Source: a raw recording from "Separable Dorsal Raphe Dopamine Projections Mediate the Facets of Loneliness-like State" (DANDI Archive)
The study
The authors image central amygdala neurons in freely moving DAT-Cre mice and ask how dorsal raphe dopamine input and 24 h of social isolation affect how these neurons represent social and non-social stimuli.

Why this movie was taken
It is one of many sessions, recorded in group-housed or isolated mice, with or without red light on the dopamine axons, in ChrimsonR or tdTomato (control) animals. This one is male C408 (subordinate rank), group-housed, ChrimsonR, red light off. Neurons express GCaMP7f (brighter when active), imaged by one-photon miniature microscope through a GRIN lens. Left: spatially filtered fluorescence. Right: same field, each pixel minus its 25th percentile in this clip. An outer ring is the lens rim and can flicker with motion; dark halos round active cells come from the filter. The authors had already band-pass filtered and motion-corrected the movie. 200 frames, 6 raw frames averaged each, about 0.3 s apart, 0 to 59.7 s, starting 8.1 min into a 16 min session, by protocol with a juvenile mouse and an object present. Approach times and spatial scale not given; contrast fixed within this movie; picture may be rotated or mirrored. The excerpt was not chosen for its content.

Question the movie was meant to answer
Which amygdala neurons, if any, change activity during the three-chamber test without stimulation, when, and where in the field?

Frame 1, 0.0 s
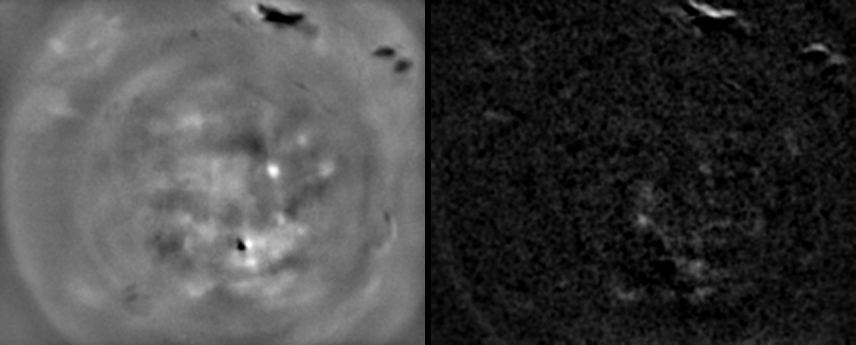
The central amygdala is mostly inhibitory (GABAergic), and in other work its intermixed neurons help turn salient, threatening or rewarding stimuli into behaviour. It receives dopamine from the dorsal raphe, among many inputs. When these neurons fire, calcium enters through voltage-gated channels and GCaMP7f brightens within a fraction of a second, then dims over roughly a second as calcium is cleared, so each signal reports a burst of activity rather than single spikes. Here the ChrimsonR-bearing dopamine axons are not driven by light, so the group-housed mouse's own inputs set the activity while a juvenile and an object are available. Without approach times, an event cannot be assigned to either.

At this moment the population is fairly quiet. One compact source, probably a soma, stands modestly above its own low level, with a fainter, diffuse patch beside it and another weak source next to the small dark spot. The diffuse glow could be neuropil or out-of-focus cells. The cell with the brightest compact signal in the filtered view is only faintly raised after subtraction, so most of its brightness is standing fluorescence, not a current burst. The strongest subtracted signals hug dark marks near the lens rim and probably reflect motion.

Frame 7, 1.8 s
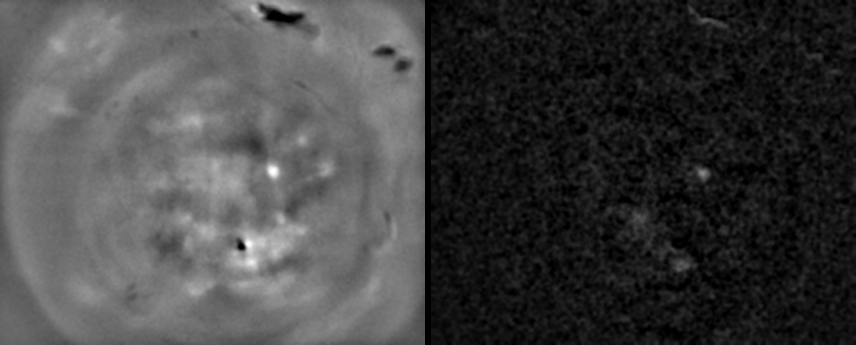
The neuron with the brightest standing fluorescence now begins a small calcium rise. It was barely above its own low level for the first second, then strengthened from about 1.2 to 1.8 s into a compact, soma-sized signal, probably as a few spikes let calcium in faster than it is cleared. A second, softer source next to the small dark spot also brightens in the last frame, so at least two separate places in the field gain activity almost together. Shared input could do this, but one near-coincidence is weak evidence.

The soma that stood out at the start fades by about 0.9 s and leaves only a diffuse glow, as expected when firing stops and calcium is pumped out. The rim signals and a thin arc low in the field vanish together around 1.5 s, which supports motion as their cause. The bright cell keeps rising after that shift and stays round, so calcium explains it better. Most other cells remain quiet.

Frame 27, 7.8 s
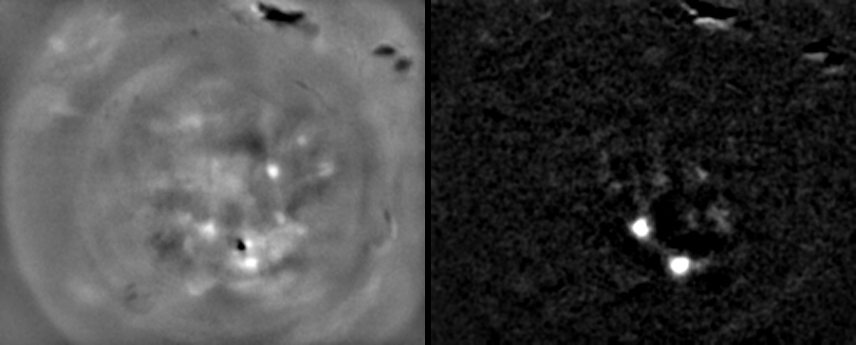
Two neurons in the lower part of the field, one beside the small dark spot and one a short way off, now carry the strongest cellular calcium signals so far, probably because each fires a burst of spikes. The earlier small rises do not build: the neuron with high standing fluorescence fades by 2.7 to 3.9 s, and the field is almost quiet at 4.8 s. A source at the edge of the dark patch flickers at 5.4 s and the cell by the dark spot is weakly up at 5.7 s, probably a few spikes each. At 6.6 to 6.9 s an elongated signal brightens next to the cell by the dark spot, not in it, so a neighbouring neuron or process is active first. The second neuron jumps at 7.2 s, about half a second before the cell by the dark spot becomes intense at 7.8 s. The second neuron lies close to the soma active at the start, but not exactly on it.

Staggered onsets within about a second fit shared drive that brings cells to threshold at different moments, though direct coupling or chance remains possible. Other neighbours rise only faintly, so recruitment is sparse. The rim marks shift at 7.8 s, but both signals are round and also brighten in the filtered view, which motion alone explains poorly. The dark area between them is probably filter halo, not inhibition.

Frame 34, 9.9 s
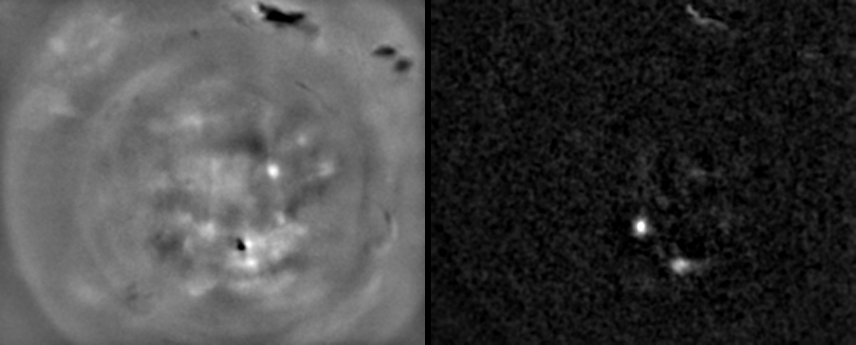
The pair's burst is ending, and the two neurons decline differently. In the filtered view, which does not saturate here, the cell beside the dark spot peaks at 7.8 s and falls at once but slowly, taking about 1.7 s to lose half its rise. Its partner stays near its peak until about 9.0 s and then halves in roughly 0.9 s. The partner therefore probably kept firing about a second longer and stopped more sharply, while the first cell's slow fall suggests tapering spikes or slower calcium removal. By 9.9 s the first cell has a faint tail, which could be a proximal dendrite or neuropil, or the neighbour that was active at 6.6 s. Near-coincident bursts with separate endings fit partly shared input plus cell-specific firing or calcium handling.

A third signal strengthens from 8.1 to 8.4 s and is mostly gone by 9.3 s. It is centred more than half a soma width to the side of the neuron with high standing fluorescence, much farther than the tissue shifts, so a brief burst in a close neighbour is more likely than movement of the bright cell. The rim signals nearly vanish by 9.3 s while the pair stays bright, strengthening the calcium reading for those two.

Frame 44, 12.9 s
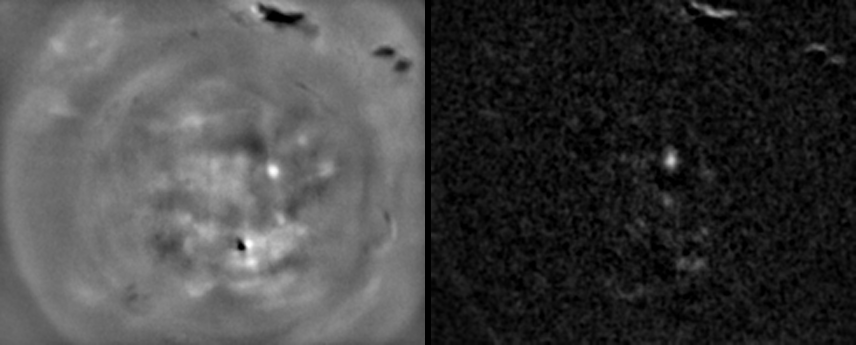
The pair's burst finishes and a different neuron becomes active. The partner cell dims steadily from 9.9 s and is nearly at its own low level by 12.3 s, a smooth decline expected as firing stops and calcium is cleared.

Beside the dark spot, the earlier "tail" brightens by 10.5 s into a second lobe, about as strong as the original, and then both fade slowly. The lobe lies exactly where the elongated signal appeared at 6.6 s, before the cell by the dark spot fired. A site that twice brightens on its own schedule fits a neighbouring neuron better than a passive dendrite or neuropil remnant, although an active process or overlapping out-of-focus light remains possible.

By 12.9 s, a compact source absent at 12.3 s has appeared higher in the field, at the edge of the dark patch and apart from the neuron with high standing fluorescence. It probably reports a fresh spike burst, in the same cell that flickered at 5.4 s. Rim marks strengthen at the same moment, but the tissue moves too little to create a compact source there, and the bright standing neuron shows no comparable change. Activity has thus passed between sparse cells, which does not show that one drives another.

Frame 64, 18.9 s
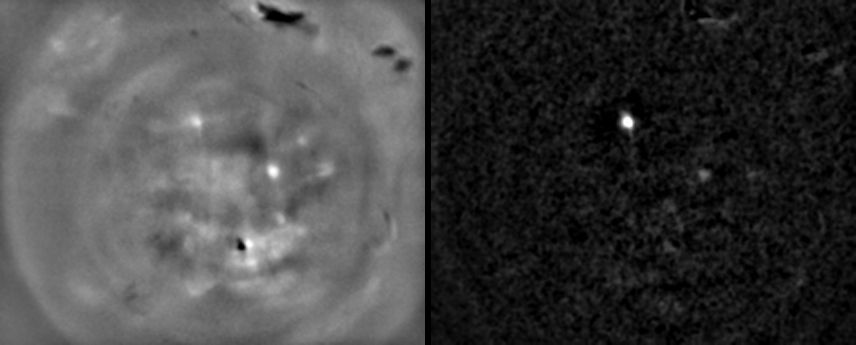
After an almost complete lull at 15.0 s, activity resumes in single neurons. The source near the dark patch was already faint by 13.8 s, so its burst was probably brief. A cell beside the dark spot then rises abruptly at 15.3 s, dips, is most intense at 16.8 s and has faded by 18.0 s, probably two closely spaced bursts. It lies about two soma widths from the member of the earlier pair, so it is a different neuron. Its solo firing therefore does not test whether the pair share a drive.

A neuron higher in the field, not strongly active before, shows a weak rise at 16.5 s, then jumps at 18.0 s and peaks at 18.3 s. By 18.9 s it has lost about a quarter of that peak but remains the strongest signal, probably because continued spikes slow the fall as calcium is cleared. It also brightens in the filtered view while the rim signals nearly vanish, so motion is a poor explanation. An elongated signal above the dark spot at 18.0 s could be a process or adjacent cells, but is gone by 18.9 s. The standing-bright neuron rises only weakly.

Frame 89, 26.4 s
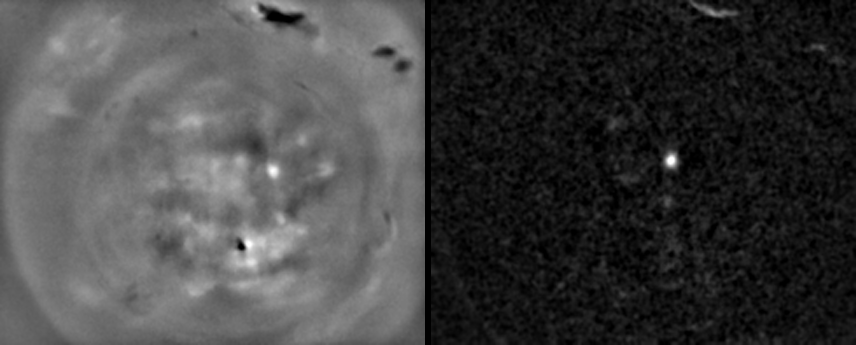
The higher neuron ends its burst, and after a short lull a different neuron takes over. The first cell stays bright at 20.1 s, is weak by 21.3 s and is gone by 22.8 s, in both views. That gradual loss probably reflects tapering firing plus calcium clearance. The standing-bright neuron holds its weak rise until about 22.8 s, then returns to near its own low level, so it probably had slightly raised firing rather than a strong burst.

By 24.0 s no cell stands out, even though the rim marks strengthen, so motion alone does not create compact, soma-like signals here. A neuron at the lower edge of the dark patch then appears by 25.2 s and is stronger at 26.4 s, probably as spikes continue. It may be the cell that was briefly active at 12.9 s, firing again. No strong partner joins it, so activity remains sparse and largely one cell at a time, with no sign here of a population-wide response.

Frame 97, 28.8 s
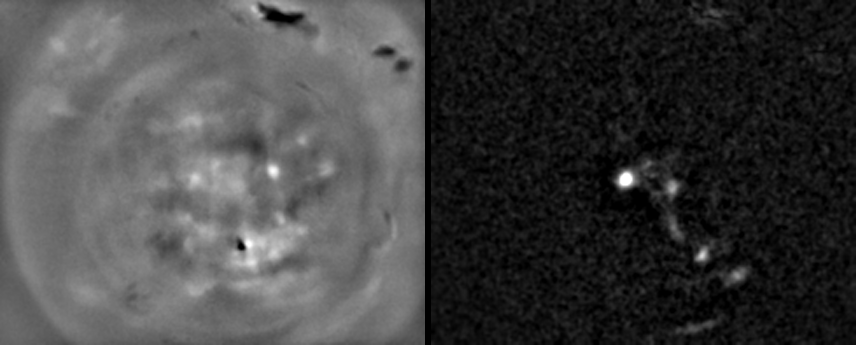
Activity passes to a new neuron and then spreads to several sites, so recruitment is briefly broader than one cell at a time. The cell at the edge of the dark patch fades steadily and is almost gone by 27.9 s, probably as firing stops and calcium is cleared. Another neuron, quiet at 26.7 s, is intense by 27.3 s, dims slightly by 28.5 s, then doubles at 28.8 s, probably a second burst before the first has cleared.

A lower neuron, faint at 27.9 s, peaks abruptly at 28.2 s and is already declining when the first neuron fires again, so the two bursts are not synchronous. A faint strand leads from beside the first neuron toward the lower cells at 27.3 s and fades by 27.9 s. At 28.2 s a strand runs up from the lower neuron as that cell fires, and at 28.8 s part of it is bright again. It therefore cannot be assigned to the first soma; it could be dendrites of either cell or co-active neuropil.

Another compact source rises along the strand at 28.8 s. An elongated signal near the lower neuron and a thin low arc also brighten from about 28.2 to 28.5 s. The rim marks are nearly still, so out-of-focus cells or processes explain these better than motion. Shared input could link the sites.

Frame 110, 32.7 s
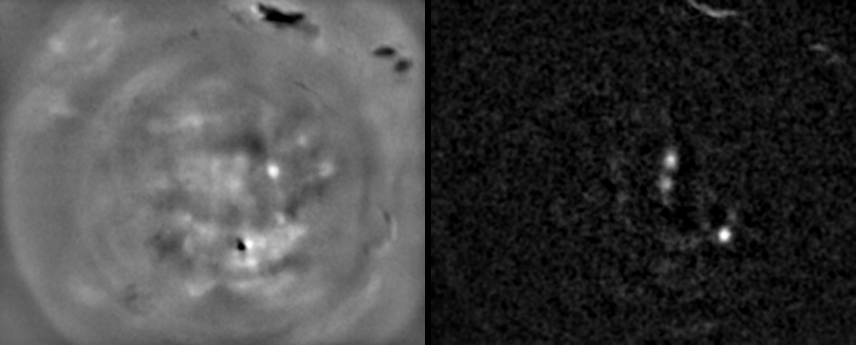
The broader episode ends quickly, and after a near-silent gap a different set of neurons takes over. The brightest soma from 28.8 s is clearly dimmer by 29.4 s, faint by 30.0 s and almost gone by 30.6 s, roughly halving every 0.5 s. That is faster than the earlier pair, so its firing probably stopped abruptly and calcium clearance set the decline. The lower neuron fades alongside it, from an earlier peak. The strand is gone by 29.4 s while the soma is still strong, which fits thin processes or neuropil clearing calcium first.

The elongated signals in the lowest part of the field behave differently: one fades by 30.0 s and weakly recovers, and another brightens sharply at 30.3 s and fades by about 31.5 s. The rim marks are nearly still throughout, so these are more likely out-of-focus neurons or processes than motion.

By 32.1 s a cell at or near the source active above the strand rises. By 32.7 s the cell at the edge of the dark patch joins, at the same position as at 26.4 s, along with an intense new neuron lower down. These round signals appear at different times, so calcium fits better than motion. The lower cells of 28.8 s stay quiet, so no fixed group is being replayed.

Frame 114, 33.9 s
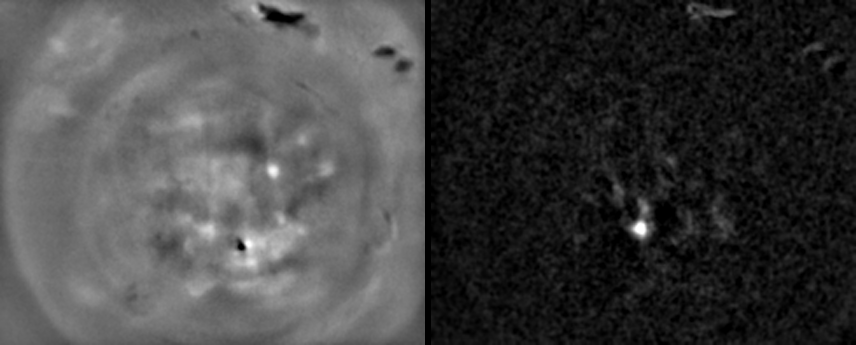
Activity passes again from one small set of neurons to another, with almost no overlap. The cell at the edge of the dark patch peaks at 33.0 s, while the source just below it and the intense lower neuron are already dimming. All three then fall together and are nearly gone by 33.9 s. Loss within about a second suggests short bursts that ended at nearly the same time, with calcium clearance setting the decline. A shared drop in input could explain this, but so could similar brief bursts.

As they fade, one member of the pair from 7.8 s, the neuron that lay a short way from the dark spot, fires again. It is quiet at 33.3 s, appears at 33.6 s and is intense by 33.9 s, probably because a strong spike burst admits calcium faster than it is cleared. Its former companion beside the dark spot stays quiet, so the two are not a fixed unit and their earlier overlap needed some common drive or was chance. A small lobe just above rises with it and could be a proximal dendrite or a neighbour. The rim marks also shift, so the fainter elongated and diffuse signals nearby may be motion, but the soma brightens in the filtered view too.

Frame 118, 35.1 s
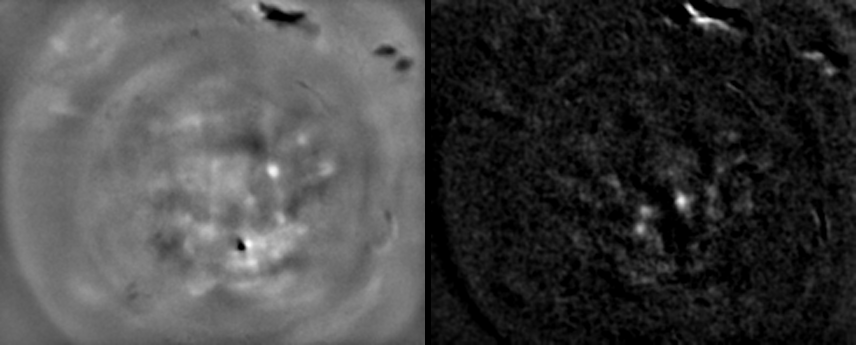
The partner neuron of the earlier pair has finished a brief burst, and another cell takes over before its calcium is fully cleared. The soma dims from 34.2 s and is only modestly bright by 34.8 s, about a second after its peak, as expected if firing stopped soon after the initial burst. The small lobe above it does not dim and roughly matches it by 35.1 s. A thin dendrite of that soma should clear at least as fast, so the lobe is more likely a neighbouring neuron with its own weak firing.

A new compact source, between these two and the neuron with high standing fluorescence, is faint at 34.5 s, clear by 34.8 s and still bright at 35.1 s, probably from fresh spikes. It rises before the strong rim shift at 35.1 s, so motion does not explain its onset. A faint strand and curved signal appear beside it at 34.8 s, possibly processes, but they change shape within one frame. The diffuse glow at 35.1 s is probably motion, not wider recruitment.

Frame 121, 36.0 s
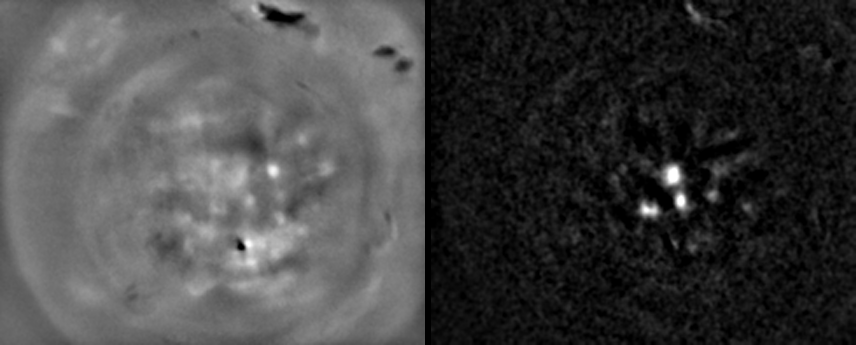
Recruitment broadens again: four neighbouring sites now hold calcium together, instead of one cell replacing another. The neuron between the partner cell and the standing-bright cell strengthens through 35.7 s and stays intense, so it probably keeps firing. A larger soma above it, below the dark patch, appears by 35.7 s and is stronger still at 36.0 s, consistent with a fresh spike burst. These signals grow as the rim signals fade, so calcium explains them better than motion.

The partner cell of the earlier pair has faded, while its upper lobe brightens and resolves into two side-by-side parts. This strengthens the case that the lobe is a separate neuron, perhaps two adjacent cells. Shared input could produce this cluster, since the sites switch on within about a second, but the staggered onsets also fit independent bursts.

A source just below the standing-bright neuron jumps at 35.4 s, then dims by more than half, probably a brief burst. Rim motion is strong at that moment, but no bright structure lies there for a small shift to mimic. The adjoining strand changes shape beside a dark band, so it is not reliable evidence of a dendrite.

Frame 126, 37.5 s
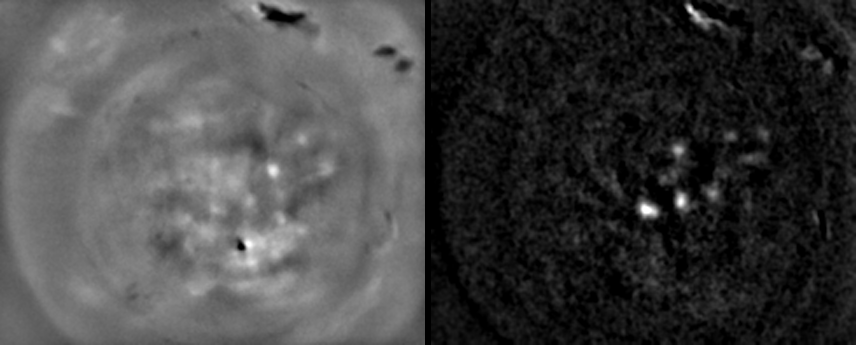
The co-active cluster comes apart cell by cell. The large soma below the dark patch is still intense at 36.3 s, then drops steeply to a faint, two-lobed glow by 37.2 s, probably because its burst ended and calcium was cleared. The neuron just below it dims only slightly, and the paired source stays intense, its part farther from that neuron now dominating. These two probably keep firing, since calcium from a single brief burst should have faded more by now. Different endings within a tight cluster suggest that any shared input is shaped by each cell's own drive or inhibition, although display saturation hides part of each decline.

As the large soma fades, a compact source at the dark patch emerges at 36.6 s and strengthens to 37.5 s. It sits about one soma width from the cell active there at 33.0 s, deeper in the patch, so it is probably a different neuron. A source beyond the standing-bright neuron rises at 36.6 s and decays by 37.5 s while the rim marks remain displaced, which fits a brief burst better than motion. The site just below the standing-bright neuron also rises again by 36.9 s. The earlier strand and dark band fade together by 36.3 s, supporting motion for those.

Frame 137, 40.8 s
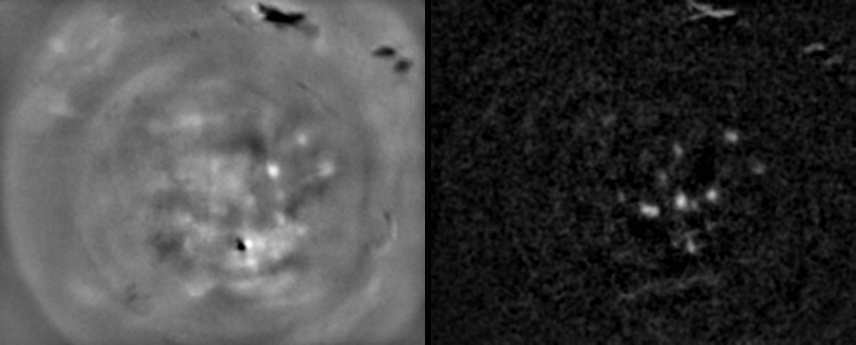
The local population re-expands to at least six sites, then contracts to a few persistent cells. Below the dark patch, activity returns by 37.8 to 38.1 s, peaks around 38.7 to 39.0 s and is nearly gone by 40.8 s. It resolves into two lobes, and the stronger one now lies about a soma width from the soma that dominated at 36.0 s. A swap of dominance between the lobes fits two adjacent neurons much better than one large cell. The source within the dark patch also persists, strongest near 38.4 s.

The cell just below the standing-bright neuron is intense at 38.4 s, dips at 39.0 s, then is intense again at 39.6 s, probably a second burst on uncleared calcium. The strand beside it appears only at 39.6 s, next to the dark band, so it is still weak evidence for a dendrite. Another neuron, just above the small dark spot, flashes at 39.0 s and almost vanishes by 39.6 s, consistent with a very brief burst; rim motion is low at its peak.

The paired source dims only slowly and its neighbour recovers after a dip, suggesting sustained or repeated firing. Prolonged overlap makes shared excitatory drive more plausible, though the cells' separate time courses argue against one synchronous event.

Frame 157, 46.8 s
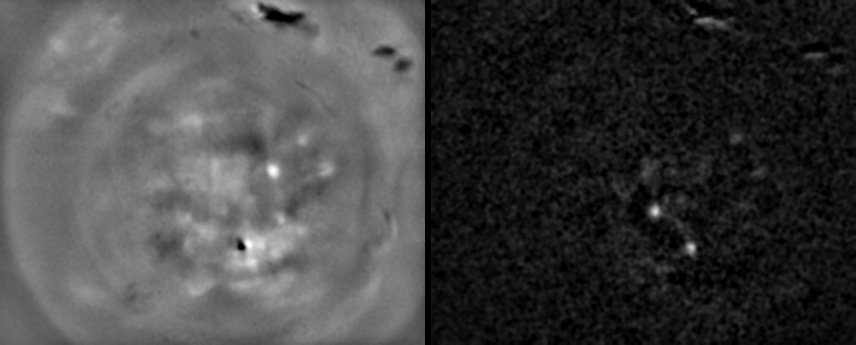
The broad episode has collapsed to two main sites that keep reactivating. The neuron just below the standing-bright cell is gone by 41.7 s, so its firing probably stopped, while the next neuron over fades to a diffuse glow that lingers weakly.

The cell beside the small dark spot takes the opposite course: it is strong by 41.7 s, weaker at 42.9 s, then bright again at 43.8 s and intense at 45.9 s, probably from repeated bursts. At the paired source, the part that dominated until 40.8 s gives way to the other, which carries the signal from 42.6 s, brightens at 44.1 s, is faint at 45.9 s and is intense again by 46.8 s, rises that imply fresh spikes. The first part reappears only briefly around 44.4 s. Rim marks are strong then and may contribute, but a lasting handover from one part to the other supports two adjacent neurons.

A faint strand extends from the lower soma at 45.9 s, with little rim signal, and nearly reaches the paired source at 46.8 s. It could be a dendrite or co-active neuropil, but does not establish a connection.

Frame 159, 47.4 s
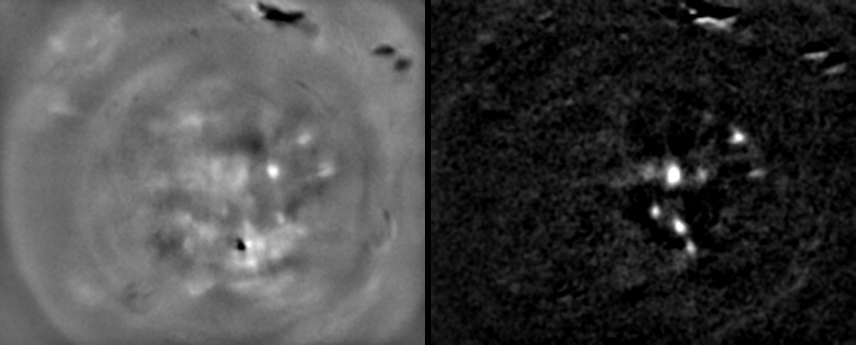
Recruitment broadens again within about 0.6 s, as at least three more sites join the two cells that were already active. The site below the dark patch is weak at 47.1 s and the most intense signal in the field by 47.4 s; it is the soma that dominated at 36.0 s. A compact source between the paired source and the lower soma follows the same course, at the position of the cell just above the dark spot that flashed at 39.0 s. The uppermost neuron, toward the rim, is already strong at 47.1 s and strengthens further. Rim signals strengthen by 47.1 s but change little afterwards, and the tissue itself shifts very little, so the jumps probably reflect calcium entering during fresh spike bursts. Near-simultaneous onset at separated sites fits shared excitatory drive or release from inhibition, though chance remains possible.

The middle source lies on the earlier strand, so that strand may partly have been this neuron's first rise or its process, rather than a dendrite of the lower soma.

The two earlier cells stay active without a comparable new rise. Signals flanking the standing-bright neuron and the bright spot nearer the rim appear with the rim shift, so they are less certain.

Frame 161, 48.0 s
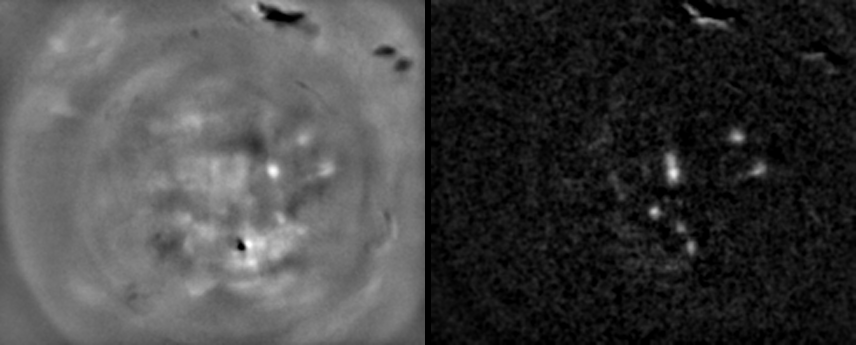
The synchronous recruitment ends almost at once, although the cells do not shut down together. The middle neuron is clearly weaker by 47.7 s and the faintest of the group by 48.0 s, so it probably fired only a short burst before calcium clearance took over. The site below the dark patch stays intense at 47.7 s, then drops. As it drops, an upper lobe becomes distinct. It lies at the edge of the dark patch, where a neuron fired at 12.9, 26.4 and 33.0 s, so it is probably that neuron starting a late burst rather than a dendrite of the soma below. The paired source dims least, suggesting some continued firing, while the lower soma fades gradually. Shared input could explain the joint onset, but each cell's own drive or inhibition probably sets its ending.

The uppermost neuron stays bright at 47.7 s as the rim signals weaken, which supports calcium over motion there too. Its neighbour nearer the rim strengthens over the same interval, probably a modest late burst. The signals flanking the standing-bright neuron vanish with the rim shift, so those were probably motion.

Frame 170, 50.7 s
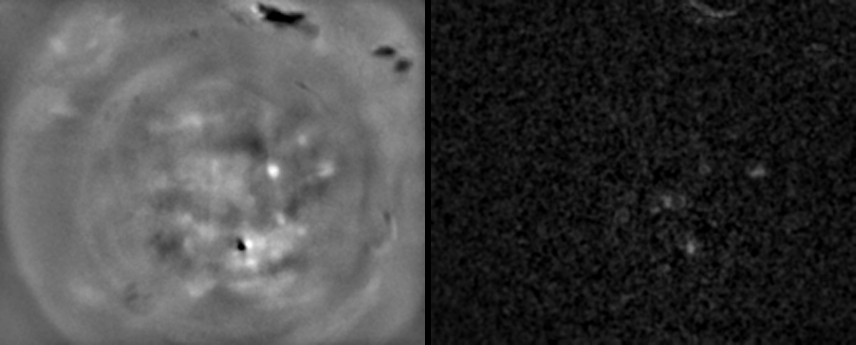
The broad recruitment has subsided to weak activity in a few cells. The uppermost neuron and the soma below the dark patch lose most of their signal by 48.6 s and are nearly gone by 49.2 s, while the middle neuron is already lost by 48.6 s, as expected when bursts stop and calcium is cleared. The cell at the edge of the dark patch peaks at about 48.3 s, when the soma below it has already fallen by two thirds, and outlasts it briefly. That delayed time course confirms separate firing of two neurons.

At the paired source, the part active at 48.0 s is almost gone by 49.2 s, when a neighbour emerges about a soma width away, clearest at 49.8 s and then diffuse. It is neither of the two parts of the pair, but lies where a weak glow lingered from about 42 to 45 s. This handover occurs with little rim motion, so it probably reports another weakly firing neuron.

The cell nearer the rim dims only slowly through 50.7 s, probably sustained by low-rate firing, although residual displacement of its standing fluorescence could contribute. The lower soma weakens to 49.8 s, then recovers modestly, possibly with a few new spikes.

